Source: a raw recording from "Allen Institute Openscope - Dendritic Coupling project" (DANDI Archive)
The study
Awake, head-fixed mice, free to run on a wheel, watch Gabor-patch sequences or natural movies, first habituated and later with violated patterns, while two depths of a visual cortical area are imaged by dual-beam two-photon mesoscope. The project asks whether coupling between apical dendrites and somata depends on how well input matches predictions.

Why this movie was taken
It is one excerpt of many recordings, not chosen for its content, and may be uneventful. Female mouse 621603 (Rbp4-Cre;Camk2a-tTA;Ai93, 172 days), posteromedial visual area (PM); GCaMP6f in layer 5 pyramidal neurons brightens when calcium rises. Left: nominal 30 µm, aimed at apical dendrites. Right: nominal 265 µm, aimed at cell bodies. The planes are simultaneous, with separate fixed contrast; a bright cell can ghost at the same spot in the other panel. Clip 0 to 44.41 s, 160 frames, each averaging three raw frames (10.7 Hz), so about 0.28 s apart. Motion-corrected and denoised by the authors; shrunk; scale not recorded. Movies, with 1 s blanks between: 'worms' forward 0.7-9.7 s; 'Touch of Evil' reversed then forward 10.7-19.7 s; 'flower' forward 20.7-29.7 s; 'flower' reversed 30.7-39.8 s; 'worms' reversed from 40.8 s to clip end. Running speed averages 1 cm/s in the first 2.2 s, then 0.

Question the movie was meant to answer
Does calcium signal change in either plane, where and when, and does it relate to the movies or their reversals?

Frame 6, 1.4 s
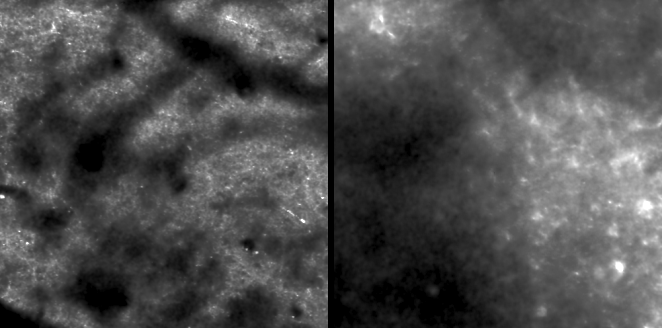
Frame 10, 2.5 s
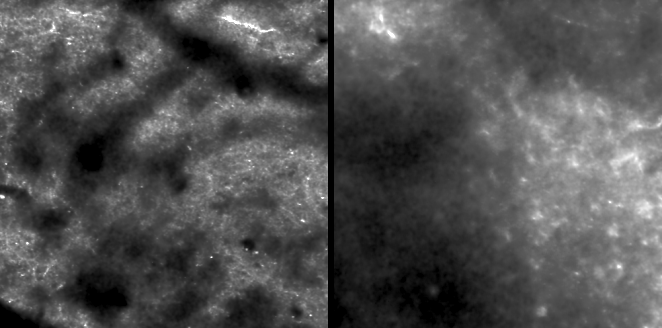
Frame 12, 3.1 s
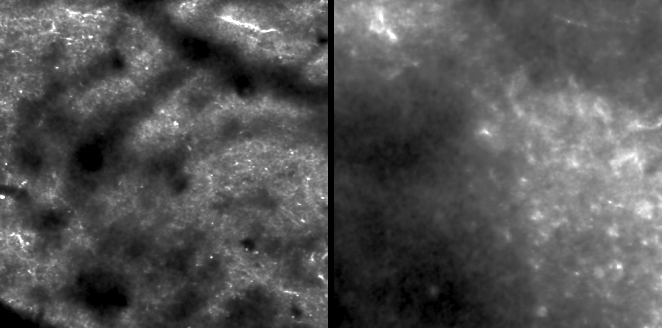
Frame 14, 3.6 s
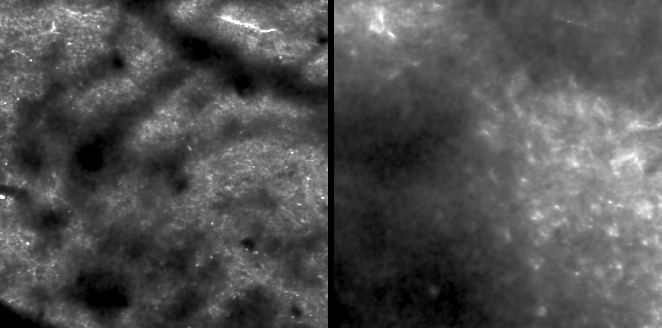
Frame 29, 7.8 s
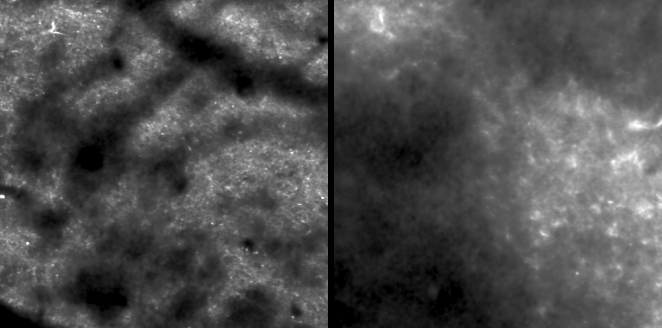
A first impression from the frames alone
Deep body and shallow process rise together in all seven bursts, weak and strong. The notes record joint rises at 1.4, 2.8, 8.7, 17.9, 28.8, 30.4 and 31.6 s, including a weak event in a blank in which the shallow process rose about half as much as at 28.8 s. The sheets show both structures bright at 1.4 and 28.8 s. A ghost would fall at the matching spot, so the lateral offset argues against one. If this is one neuron, tuft calcium follows deep calcium in a graded way, with no clear all-or-none tuft spike. That bears directly on the coupling question. One neuron is inferred; no dendrite was traced.

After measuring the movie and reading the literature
Deep neuron and shallow branches fire together, unevenly
In an awake mouse's visual cortex, a deep structure and a sideways-offset thin process near the surface, probably parts of one nerve cell, brightened together in all eight bursts of a 44-second clip, but the sizes did not match simply and nearby surface segments varied.

What could not be tested comes first: no dendrite was traced, and neither undenoised data nor the full session was available. That the two structures belong to one neuron is therefore inferred.

What is seen is firm. A compact deep structure brightened eight times in 44 s, and in 8 of 8 a thin shallow process about 48 pixels away brightened in the same 0.28 s frame; shifting the event times gives at most 3 of 8. The deep trace alone finds the process (r=0.93), and the reverse search finds the deep body. There is essentially no copy at the matching spots, so a ghost is unlikely. The first reader listed seven events and missed 10.3 s; both weak events fall in blanks.

One neuron is the likeliest reading (about 80%). One day later in the same mouse the deep body and two of three shallow segments light together in the one large event; the third is nearly absent. On day 168, a deep spot near the registered position has six partners in 5 of 5 large bursts, with strong crosstalk and weak registration as caveats. Six of 12 deep spots here beat their null for some shallow pixel, so such pairing is not unique. The deep structure may be an apical trunk rather than a soma.

The claim of graded coupling does not stand as written. Clipping affects most deep-core pixels in the strongest burst, and a wide ROI catches other neurons' dendrites. Weak deep events give weaker shallow ones, but unclipped pixels of the named process do not track deep size significantly (r 0.33-0.56, n=8), whereas two other segments do (r 0.72-0.88).

Those segments also differ: 2 of 12 measurements in six strong bursts are near silent (a at 8.7 s, c at 31.6 s). Against a biological reading, day 168 shows 0 of 30 dropouts, and the second case coincides with a co-active neighbour. I put branch-selective dropout at 0.18.

Effect of processing: display clipping distorts amplitudes; denoising could weaken or smear brief signals; three-frame averaging hides onset order; the excerpt has no repeated condition, so reversal cannot be tested. None of these readily produces joint, laterally offset events in 8 of 8.

The nearest paper opened, PMC6974354, already reports strong trunk-tuft coupling, amplitude-dependent loss toward the tuft and rare branch-specific events in V1. What is left is one further example, in PM. Decisive work: unclipped, undenoised full-session amplitudes and a traced stack.

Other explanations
(1) Two or more synchronised neurons: about 15%. For: dense labelling, and a neighbouring deep structure is co-active at 31.6 s (deep footprint correlation 0.50-0.69 at frames 114-115). Against: 8 of 8 and the same geometry on day 173. (2) Optical ghost: under 3%; wrong place and near-zero slopes. (3) Motion or common brightness: under 2%; shifts 0.1 px or less and local footprints. (4) For segment dropouts only: other neurons in the ROI, z movement or denoising loss, together about 80%. Local fine structure near a at 8.7 s (0.85) is no worse than when a was bright (0.77-0.82), which speaks against a large z shift but not against denoising. (5) Visual or reversal drive: not testable; no condition repeats in the clip.

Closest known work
NEAREST: PMC6974354, Francioni et al. 2019 (opened). Same: awake mouse layer 5, two-depth imaging; peak amplitudes correlate trunk-tuft 0.92, soma-trunk 0.74, tuft branches 0.92; almost all tuft events occur in the soma; about 40% of somatic events fade toward the tuft, mainly small ones; branch-specific events under 3%, mainly small; no dependence on visual stimulation or locomotion. Its Figure 2C caption describes the proximal-distal amplitude plot. Differs: V1, sparse label, traced cells, 170 um gap; here PM, dense line, untraced. It warns that dense labelling can mimic local events, and it summarises Beaulieu-Laroche et al. 2019 (not opened): 73.4% of somatic events paired with dendritic ones. LEFT AS NEW: only one more example, in PM, during movies. PMC8979587 (opened): layer 2/3 back-propagating spikes fail to evoke calcium in particular branches; a stable branch property there. PMC10860604 (opened): related project, cells not paired. PMC13537764 (opened): frontal layer 5 tufts and somata; allows segments of one neuron to fall in separate ROIs.

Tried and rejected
A wide 4 px shallow ROI: it mixes at least two other processes and creates false shallow-only events. Clipped peaks for any slope: log-log slopes 1.32, 0.51 and 1.7 for a, b, c with n=8. Ghost and xy motion: rejected. My first draft said only two of 12 deep spots beat their null; rechecking a check gives six, so that claim was withdrawn. In day 168, two shallow-only events occur (segment 1 at frame 88, segment 5 at frame 102), possibly from other processes. Stimulus relation: not testable.

